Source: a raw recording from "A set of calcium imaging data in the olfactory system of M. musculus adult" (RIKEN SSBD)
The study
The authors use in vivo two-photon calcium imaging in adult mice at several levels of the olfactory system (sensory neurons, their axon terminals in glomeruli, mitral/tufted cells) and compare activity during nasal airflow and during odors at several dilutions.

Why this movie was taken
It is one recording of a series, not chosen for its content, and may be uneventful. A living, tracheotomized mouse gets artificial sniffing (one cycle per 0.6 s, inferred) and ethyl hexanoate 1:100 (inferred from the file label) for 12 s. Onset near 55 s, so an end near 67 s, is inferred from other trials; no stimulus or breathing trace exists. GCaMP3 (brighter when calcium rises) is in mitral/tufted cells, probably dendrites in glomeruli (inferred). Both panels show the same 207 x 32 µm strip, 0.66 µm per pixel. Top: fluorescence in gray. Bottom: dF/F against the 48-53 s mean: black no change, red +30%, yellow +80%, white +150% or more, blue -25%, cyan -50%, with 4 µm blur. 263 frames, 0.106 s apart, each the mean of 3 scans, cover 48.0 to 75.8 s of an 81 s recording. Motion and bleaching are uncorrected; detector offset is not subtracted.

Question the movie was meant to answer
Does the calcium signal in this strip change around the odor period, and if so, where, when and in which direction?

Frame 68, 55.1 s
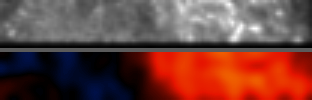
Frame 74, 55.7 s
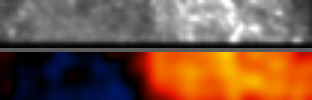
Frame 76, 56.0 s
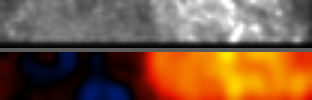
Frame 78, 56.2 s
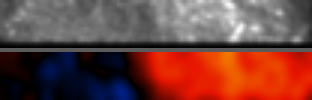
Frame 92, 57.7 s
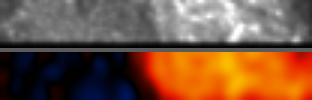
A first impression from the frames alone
Adaptation removes the sustained calcium more than the sniff-by-sniff swing. Frames and measured notes: troughs fall from about 33-36% to about 13%, losing well over half, whereas the crest-to-trough swing goes from about 27 points to roughly 19-28 late in the odor. The kymograph shows the troughs deepening while separate crests persist. Inference: the odor volley of each sniff is largely preserved while a tonic component fades, through less lasting depolarization, less glutamate between inhalations, or faster calcium clearance. Simple sensory desensitization or loss of focus should scale both parts alike. The notes describe only an overall decline.

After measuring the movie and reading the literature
Odor fading lowers calcium's floor, not its swing
In 4 of 4 repeats of a 12-second odor in one mouse field, the calcium level between sniffs fell by a third to a half while the rise and fall with each sniff shrank by about a tenth, but a general weakening of the response, seen through a compressive sensor or on a sinking baseline, explains this at least as well as separate adaptation.

The tests that could assign a mechanism (sensory terminals, several doses, a faster or calibrated indicator) could not be run, and those that could do not require separate adaptation.

What is seen: during 12 s of ethyl hexanoate the right-hand glomerular territory brightens with each artificial sniff, every 0.597 s, and the response fades. In the main trial the level between sniffs falls from 0.37 to 0.17 dF/F while the swing goes from 0.34 to 0.31. In 4 of 4 trials of this field the swing keeps 84-91% of its early size and the trough, above its pre-odor level, 54-68%. All 20 sub-regions agree. Colour scale, detector offset and frame averaging cannot create the difference.

The first reader's inference assumed that simple desensitization shrinks both parts alike. That requires a fixed floor and a linear readout. The floor moves: after odor the territory sits 0.05-0.13 lower, and its small airflow-locked swing is 43-66% of its earlier size, whereas the left territory's airflow swing is not reduced. Above the lowered floor the difference is clear in 1 of 4 trials, marginal in 1 and absent in 2. The readout may be compressive: one gain falling to about half under a ceiling of 1.2 dF/F predicts the early swing within about 0.035 dF/F in 4 of 4. In leave-cycles-out tests, independent pedestal and swing is best in 0 of 4 trials; a saturating common gain beats it in 3, and a common gain with a drifting floor does so in the fourth.

These tests favour but do not prove my reading. The error differences are 1-5%, residuals are autocorrelated, and gain and ceiling trade off. The flat early crests predicted by compression are missing in the main trial, brighter sub-regions do not keep swing better, and trial 25 shows no sign of saturation once its floor may drift. A lateral drift of 0.33-0.44 um, with possible depth change, may add to the lowered floor.

I favour a common loss of drive seen through compression, a sinking floor or both (about 75%), over selective loss of a tonic component (about 12%). The cause, receptor or circuit, is untested, and nothing here extends beyond one field, odor and dose.

Nearest in print is PMC8059884, which reports adapting and tonic inhalation-linked glutamate onto the same dendrites; PMC5951802 reports slow decline in continuous odor. Only the separate trough and swing figures are left as new, and the source paper could not be checked.

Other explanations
1. Sinking floor (slow inhibition, hyperpolarization or loss of tonic airflow drive) with common scaling; about 35%, may coexist with compression. FOR: floor stays 0.05-0.13 low until the clip ends; common gain plus linear floor drift beats independent parts in cross-validation in 3 of 4 (22, 21, 25; not 24) and is the best model in 25; post-odor floor removes the effect in 24 and 25. AGAINST: full explanation needs a late floor of -0.20 to -0.23 in 21 and 22, below the observed -0.12 to -0.15.
2. Distinct tonic component fades (first reader); about 12%. FOR: unequal decline 4 of 4 on a fixed linear baseline; simple proportional scaling is the worst model by BIC in 4 of 4 at zero floor. AGAINST: not best in any of 4 trials once floor or compression is allowed; the premise that uniform desensitization scales both alike fails with a compressive readout or moving floor; the first sniffs already leave troughs of 0.30-0.47, among the highest of the trial, so no slow build-up is seen.
3. Drift, depth change or bleaching as main cause; about 5%. Lateral shift up to 0.33-0.44 um during odor, registered shape correlation 0.92-0.98. A uniform 6-14% baseline loss moves the trough ratio to 0.70-1.22. AGAINST: left and gap regions do not dim alike; the left airflow swing is not reduced. Left OFF brightening could conceal some dimming.
4. Faster calcium clearance; about 5%. No clear waveform change, but only 5.6 frames per sniff.
5. Frame sampling or colour scale: excluded.

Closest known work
Nearest: PMC8059884 (opened). Glutamate onto mitral/tufted dendrites under 2 Hz inhalation adapts or facilitates over successive inhalations, more adaptation at high concentration; tonic and inhalation-linked components described; calcium highly correlated with glutamate. Same: slow adaptation across sniffs in mitral/tufted glomeruli. Differs: 2-4 s odor and, in passages read, one amplitude index. Left as new: only the separate late/early figures for trough and swing over 12 s, in one field.
PMC5951802 (opened, passages): postsynaptic glomerular responses (GCaMP3) rise then slowly decrease until odor offset. Differs: free breathing; no trough/swing split in passages read.
PMC4585128 (opened, passages; abstract): 30 s odor depresses later responses, attributed to reduced peripheral input. Before/after design.
PMC6597857 (opened, passages): artificial inhalation at 0.25 Hz; excitation outlasting a sniff may shape tonic excitability.
PMC4672005 (opened, passages): in spikes, adapted responses move toward lower-concentration responses.
PMC4630588 (opened, passages): current calmodulin-based indicators likely distort fast signals by apparent saturation and integration; supports compression in principle only.
PMC3610170, PMC7378796 (opened, passages): sniff-locked signals; no such split seen in passages read.

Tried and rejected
Proportional scaling on a fixed zero baseline: worst BIC in 4 of 4. Frame aliasing: harmonic fits give the same result. Display nonlinearity: panels agree. Saturated pixels: 0.03%. Bleaching as main cause. Local artefact: 20 of 20 sub-regions agree. My own stronger first claim, that BIC favours saturation, was softened: residuals are autocorrelated and trial 25 prefers a drifting floor. The first motion script failed and was rerun; a last search was refused.

